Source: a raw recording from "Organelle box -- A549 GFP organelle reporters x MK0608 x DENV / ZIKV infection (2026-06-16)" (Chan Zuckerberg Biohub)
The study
Live A549 human lung adenocarcinoma cells carrying a GFP organelle marker and an mCherry virus reporter are filmed with or without dengue or Zika virus, and with the viral genome replication inhibitor MK-0608 or DMSO vehicle.

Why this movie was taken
It is one of 8 fields from well B1, uninfected with 30 µM MK-0608, a drug-only control for the infected wells. Nobody chose it for what it shows. Top left: GFP-SEC61B (endoplasmic reticulum), maximum projection that may not span the full cell depth. Top right: label-free phase, one plane. Bottom left: mCherry pAL40, a dengue infection sensor; from general knowledge, such sensors are anchored in the endoplasmic reticulum and move into the nucleus once cut by the viral protease. Bottom right: merge, GFP green, mCherry magenta. Spinning-disk confocal, 0.353 µm per pixel. Only 4 frames, at 0, 6, 12 and 18 h after the first, so cells may move, divide or detach unseen. Contrast is fixed, gamma 0.7; bright parts can saturate. Bleaching, drift and focus are uncorrected. Fields of one well may overlap and are not independent replicates.

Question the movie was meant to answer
Without virus but with the drug, do the endoplasmic reticulum marker, the sensor's distribution and the cells' number and shape change over 18 h?

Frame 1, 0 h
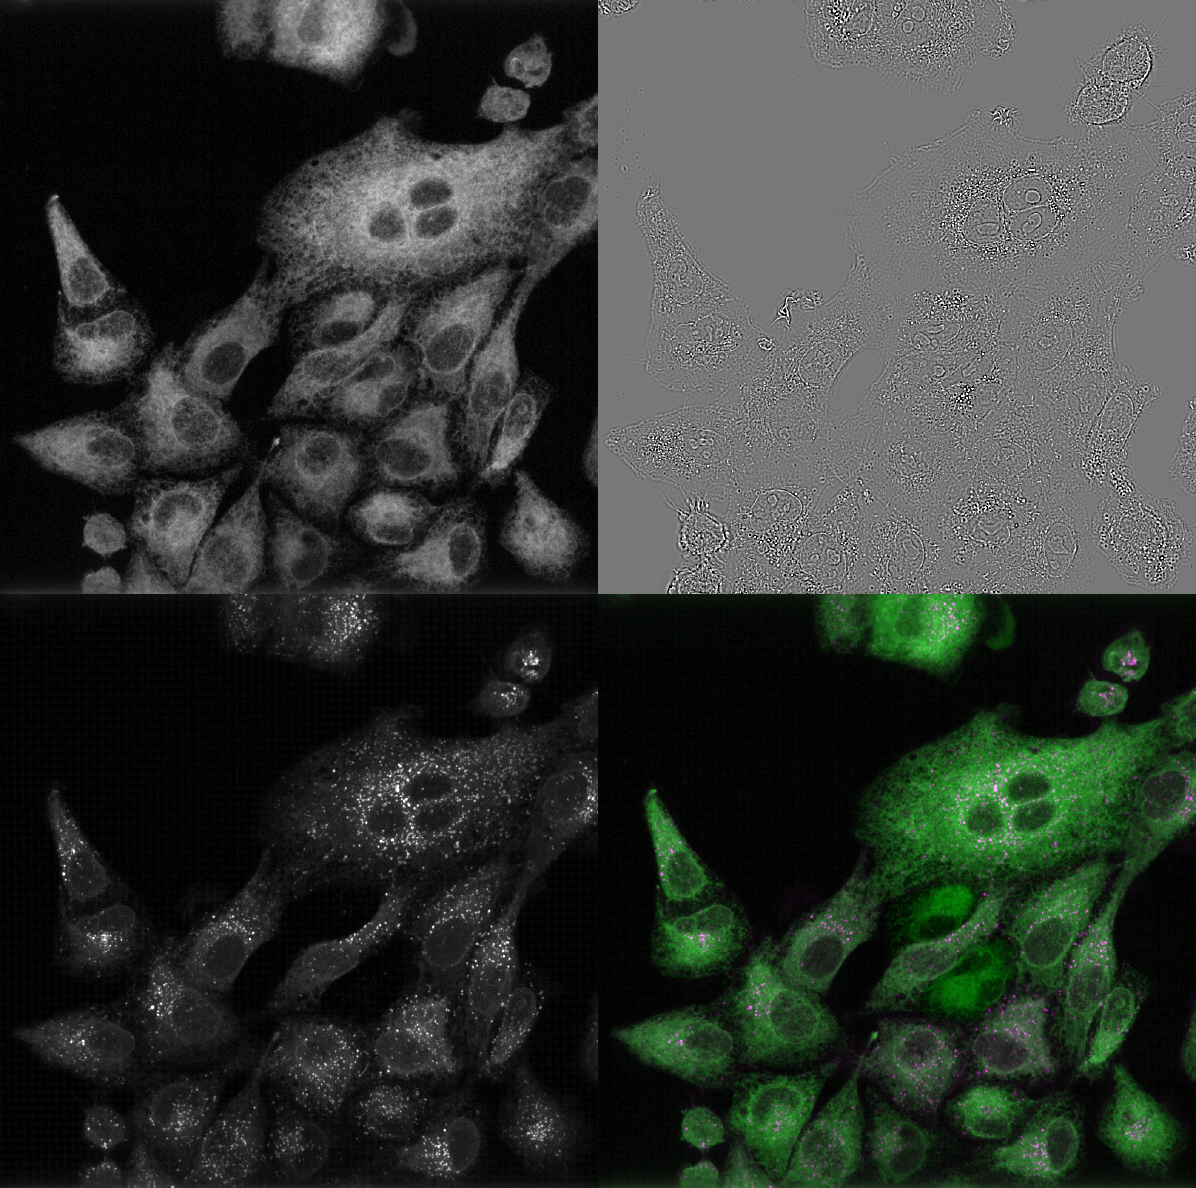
These A549 cells are running their ordinary secretory and growth programme, with no virus to disturb it. SEC61B, a subunit of the channel that threads new proteins into the endoplasmic reticulum, marks a continuous membrane system here: dense sheets around each nucleus, a lacy network toward the cell edge, and the nuclear envelope as a rim. The sensor should sit in the same membranes until a dengue protease cuts it and frees mCherry to enter the nucleus. MK-0608 is a nucleoside analogue aimed at the viral polymerase, so with no viral target any change would point to off-target effects, normal growth or imaging stress.

The sensor looks uncut: it gives a faint reticular signal and nuclear rims, while nuclei stay dim. Its bright perinuclear puncta are probably lysosomes, where mCherry resists degradation, though sensor aggregates are possible. Two central cells carry SEC61B but almost no sensor, so they could not report infection.

Most cells are spread and attached, with open space to grow into. One giant cell holds three nuclei, consistent with failed cytokinesis or fusion before filming. Division is probably already under way: two small round cells at the colony's lower margin face each other across a narrow neck, with sensor puncta crowded at the facing surfaces and a faint sensor bridge between them, as in late cytokinesis. A second compact pair, above the giant, may also be recent daughters or poorly attached cells.

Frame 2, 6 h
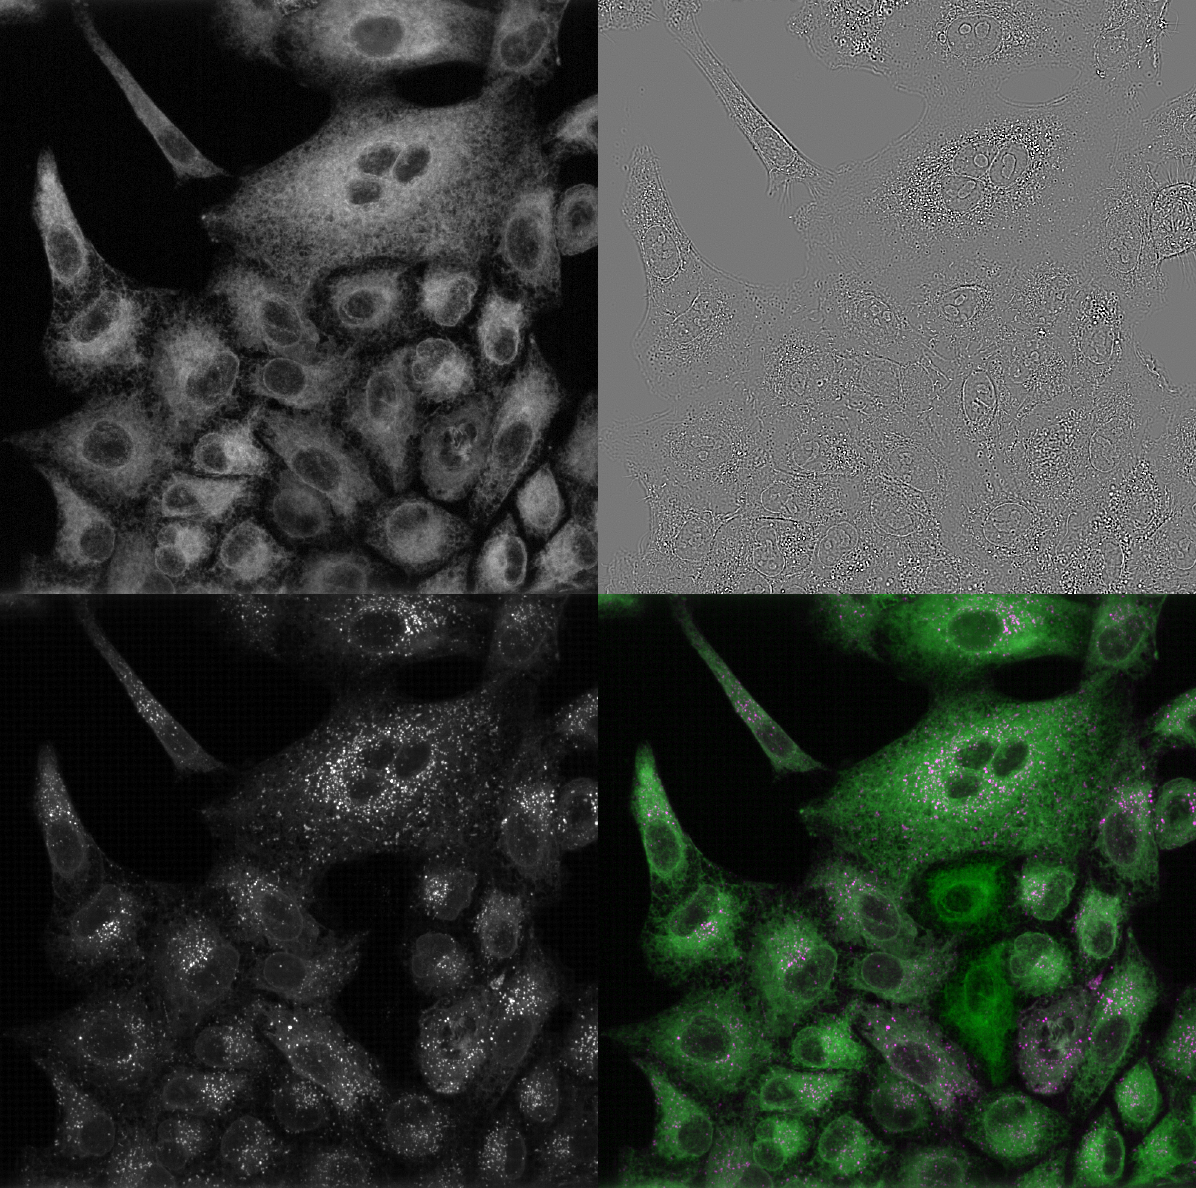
The colony is rearranging and filling in, as motile, growing A549 cells do, with no sign that the drug has halted them. The trinucleate giant has kept its three nuclei while they regrouped inside it, and it now touches the cells above. A long, thin cell, probably a migrant, stretches across open space. The two sensor-poor cells have moved apart as the cell between them left. They still lack sensor, which supports low expression rather than cleavage.

More cells are present, many of them small, below the giant and near the lower edge. Division probably contributes, along with immigration, but six hours unseen hides which. One rounded cell at the colony's edge may be preparing to divide. Another has SEC61B membrane crossing its nuclear region, from either a deeply folded envelope or a mitotic stage.

Elsewhere the SEC61B network and nuclear rims stay intact, and nuclei stay low in sensor. Puncta look more plentiful around the giant's nuclei, perhaps from continuing lysosomal turnover or clustering.

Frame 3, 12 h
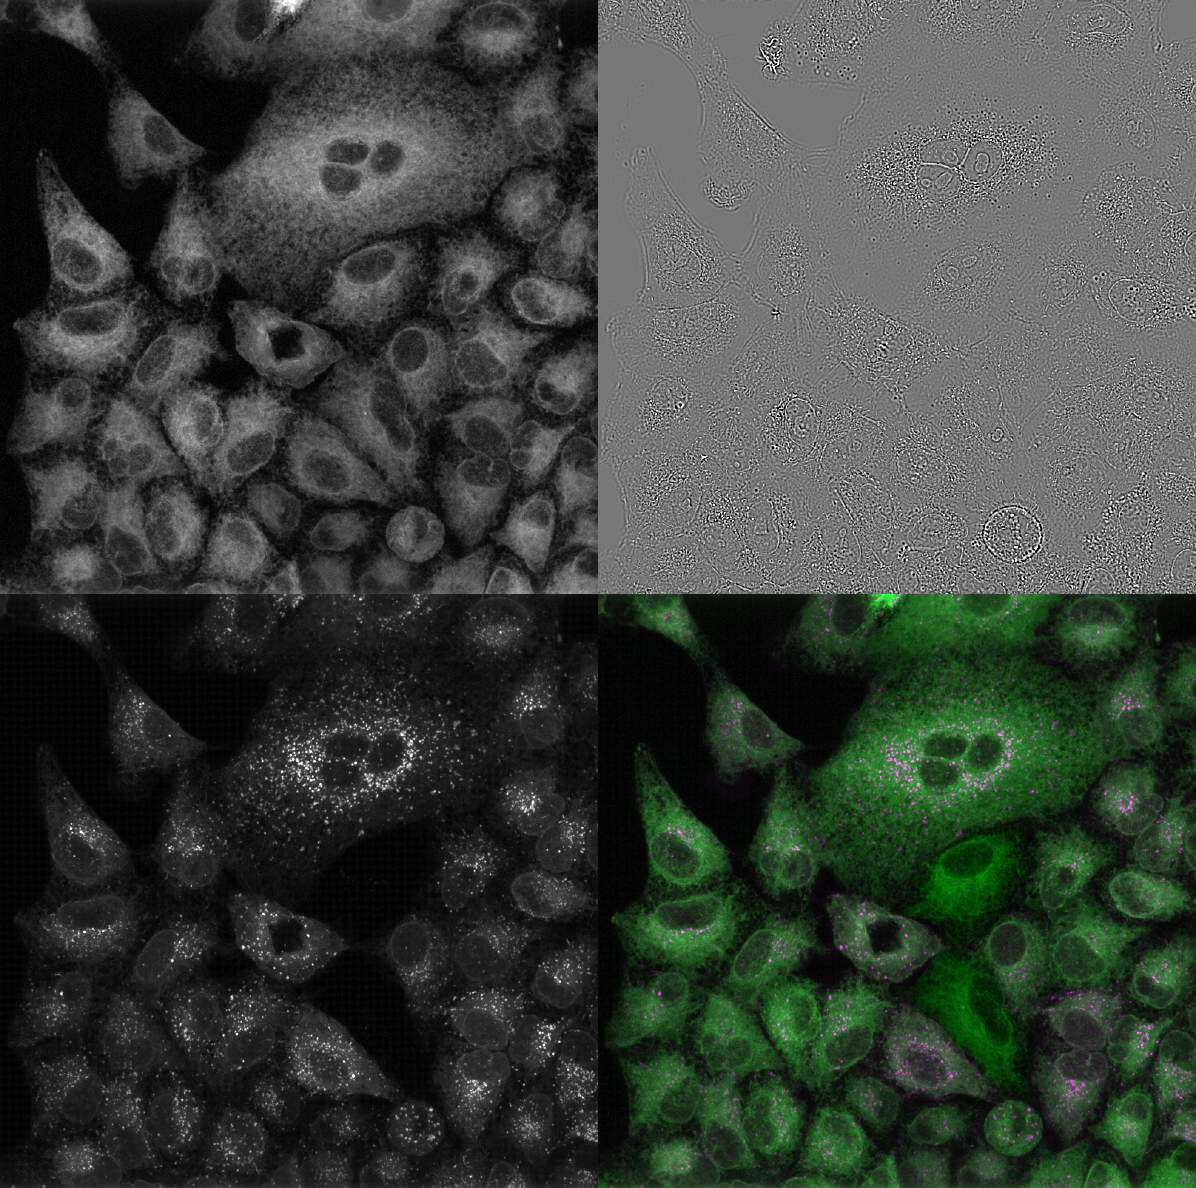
The colony is still proliferating under the drug, now with stronger evidence for division. The sensor-rich cell whose nuclear region was crossed by membrane at 6 h appears to have been replaced by two adjoining cells with the same sensor-rich balance, probably its daughters, which favours the mitotic reading. Near the lower edge, a rounded, phase-bright cell with disorganised SEC61B and scattered puncta is probably mitotic. Below the giant, a still-spread cell has lost its smooth nuclear rim around a sharp, angular void about 10 µm across. The void holds almost no SEC61B or sensor and is far darker than intact nuclei, so a merely deformed nucleus is unlikely. It could be mitosis, when endoplasmic reticulum is kept out of the spindle region (PMC9066052), though a vacuole is possible.

Cells are more numerous and packed, so crowding may explain their compact shapes. The giant has spread further while keeping three intact nuclei, and its puncta are still densest around them. Sensor stays low in interphase nuclei, with no sign of cleavage, and both sensor-poor cells still lack it. Elsewhere, the SEC61B network looks normal.

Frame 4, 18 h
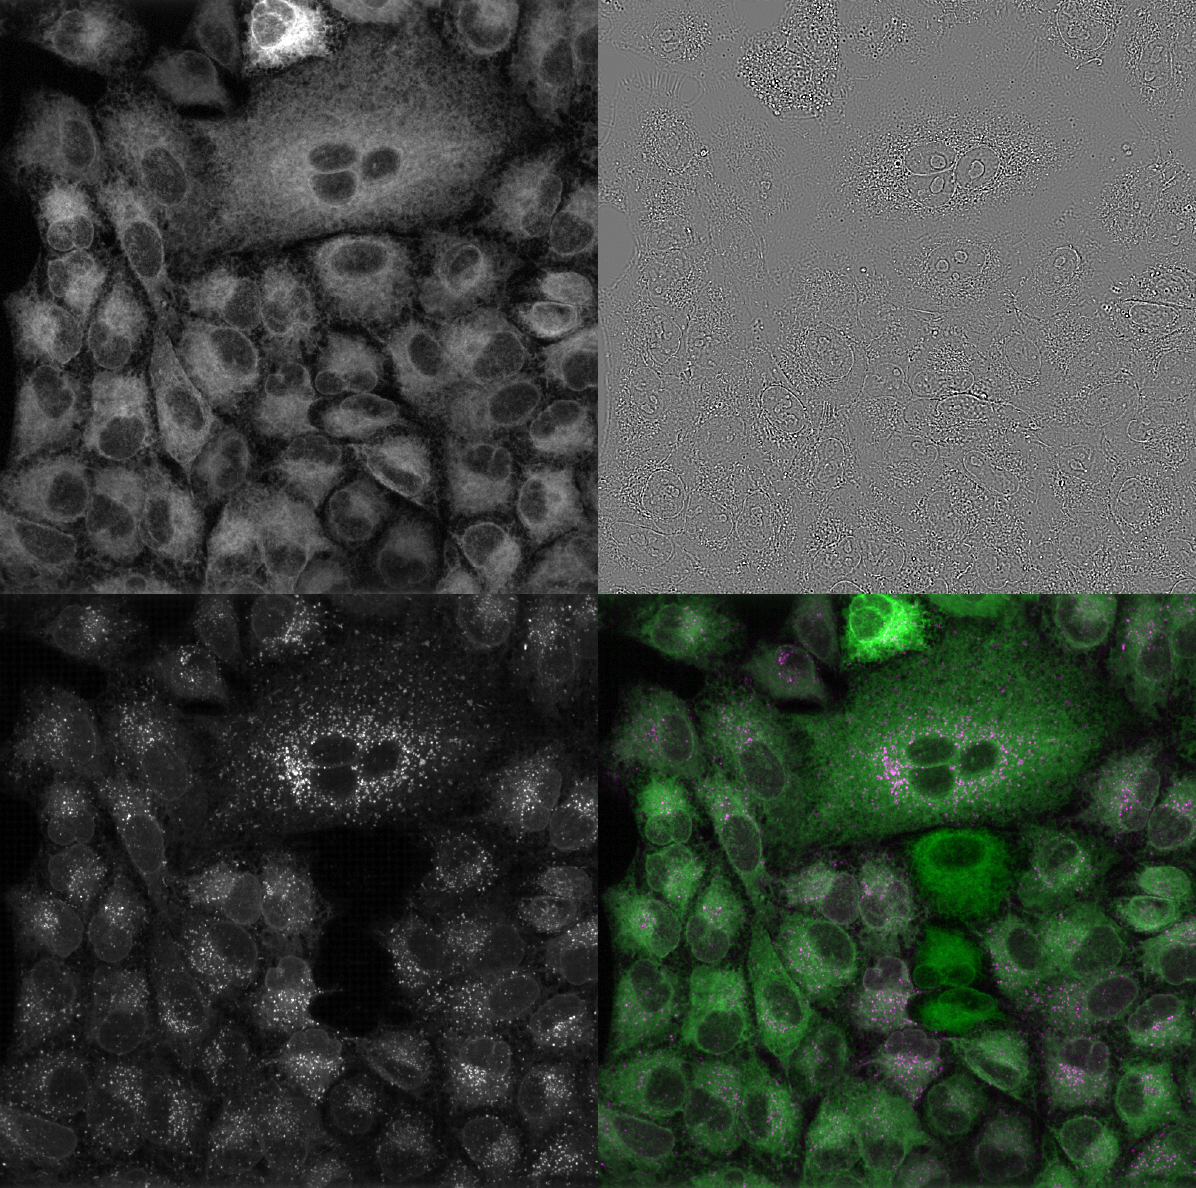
Division now has its clearest evidence: the lower sensor-poor cell is replaced by two adjoining small cells with the same strong SEC61B and almost no sensor, probably its daughters. Inheritance of that balance fits low or lost sensor expression passed on at division, while the upper sensor-poor cell remains single. Beside them, the single sensor-rich cell of 12 h is replaced by two neighbours with the same rich balance, another probable division. The cell with the angular void is gone, and two sensor-rich cells with smooth nuclear rims lie nearby. They are probably its daughters, favouring mitosis over a vacuole. The rounded cell near the lower edge is also gone, but its fate is unclear.

Neighbours have filled much of the open space, packing cells tightly below the giant, whose three nuclei still have not divided. Its puncta now form a dense patch on one side of them. An exceptionally SEC61B-rich cell has moved in from the upper edge, where it was already bright, so the brightness did not arise in this interval; its cause is unknown.

Reticular SEC61B and perinuclear puncta persist, and no nucleus gains strong sensor signal. The faint haze in nuclei stays near half the cytoplasmic level, from overlying membrane or slight background leakage rather than new cleavage. The drug has not blocked growth, but slight slowing would need the vehicle control.

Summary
SEC61B, part of the channel that feeds new proteins into the endoplasmic reticulum, marks sheets around nuclei, peripheral network and nuclear envelope. The uncut sensor should occupy the same membranes; a published sensor of this type moves to the nucleus once the viral protease cuts it (PMC9640912). With no viral protease, its faint reticular signal, nuclear rims and dim interphase nuclei persist from 0 to 18 h; bright perinuclear puncta are probably lysosomes retaining mCherry. At 0 h, A549 cells form an open colony around a trinucleate giant, and one small pair seems to be finishing cytokinesis. By 6 h they have rearranged, and many small cells occupy space below the giant. At 6 and 12 h, a few cells lose smooth nuclear rims or round up, probably in mitosis, when the envelope normally breaks down and endoplasmic reticulum is reorganised. Later pairs of similar neighbours are probably daughters, most clearly the sensor-poor pair at 18 h. Division, probably with immigration, brings a rough count, edge cells included, from about 32 to 38, 50 and 54. The giant's visible area grows by almost half, and its puncta increase but spread outward with it rather than drawing in toward the nuclei.

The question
Partly answered. Cell number rises in this field across all four frames, and cells become more compact as they crowd, while the giant spreads. Two uninfected vehicle fields, counted as roughly, grew about 1.6-fold against 1.7-fold here, so no large slowing by the drug shows, but so few fields cannot exclude a small one. The SEC61B network keeps its normal organisation, apart from probable mitotic changes at 6 and 12 h. The giant's SEC61B signal falls by about a third, mostly by 6 h, while its signal summed over the growing area hardly changes. This fits spreading and dilution better than loss or bleaching, though a projection cannot prove it. The sensor stays low in interphase nuclei, near half the cytoplasmic level throughout, whereas most nuclei in a dengue-infected vehicle field fill with it by 12 h; nothing here suggests cleavage. The drug therefore permits growth. Six-hour gaps hide division rate, migration and death, and one field cannot represent the well.

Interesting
First, the giant keeps three nuclei for 18 h without visibly dividing, while its total puncta signal rises by about 40%, mostly in the first 12 h. It may be a polyploid, arrested cell accumulating lysosomes. Its persistence is certain, arrest is a guess. Longer filming with DNA and lysosome dyes and a senescence assay would test this.

Second, the sensor-poor state persists for 18 h and probably passes through one division. This suggests stable loss or silencing of the sensor, leaving a lineage blind to infection. Clusters of sensor-poor cells also occur in another field of this well, so it is not a single oddity. I am fairly confident in the low signal, less in the cause. Sorting and regrowing these cells, then measuring sensor DNA and RNA, would separate the two.

Third, some cells have lobed or paired nuclear profiles, possibly from faulty mitosis, normal A549 variation or overlap in the projection. Uninfected vehicle fields also contain lobed nuclei and multinucleate cells, so the drug need not be the cause; whether it changes their frequency is untested. Stacks with a DNA dye, scored blind against vehicle, would test it.

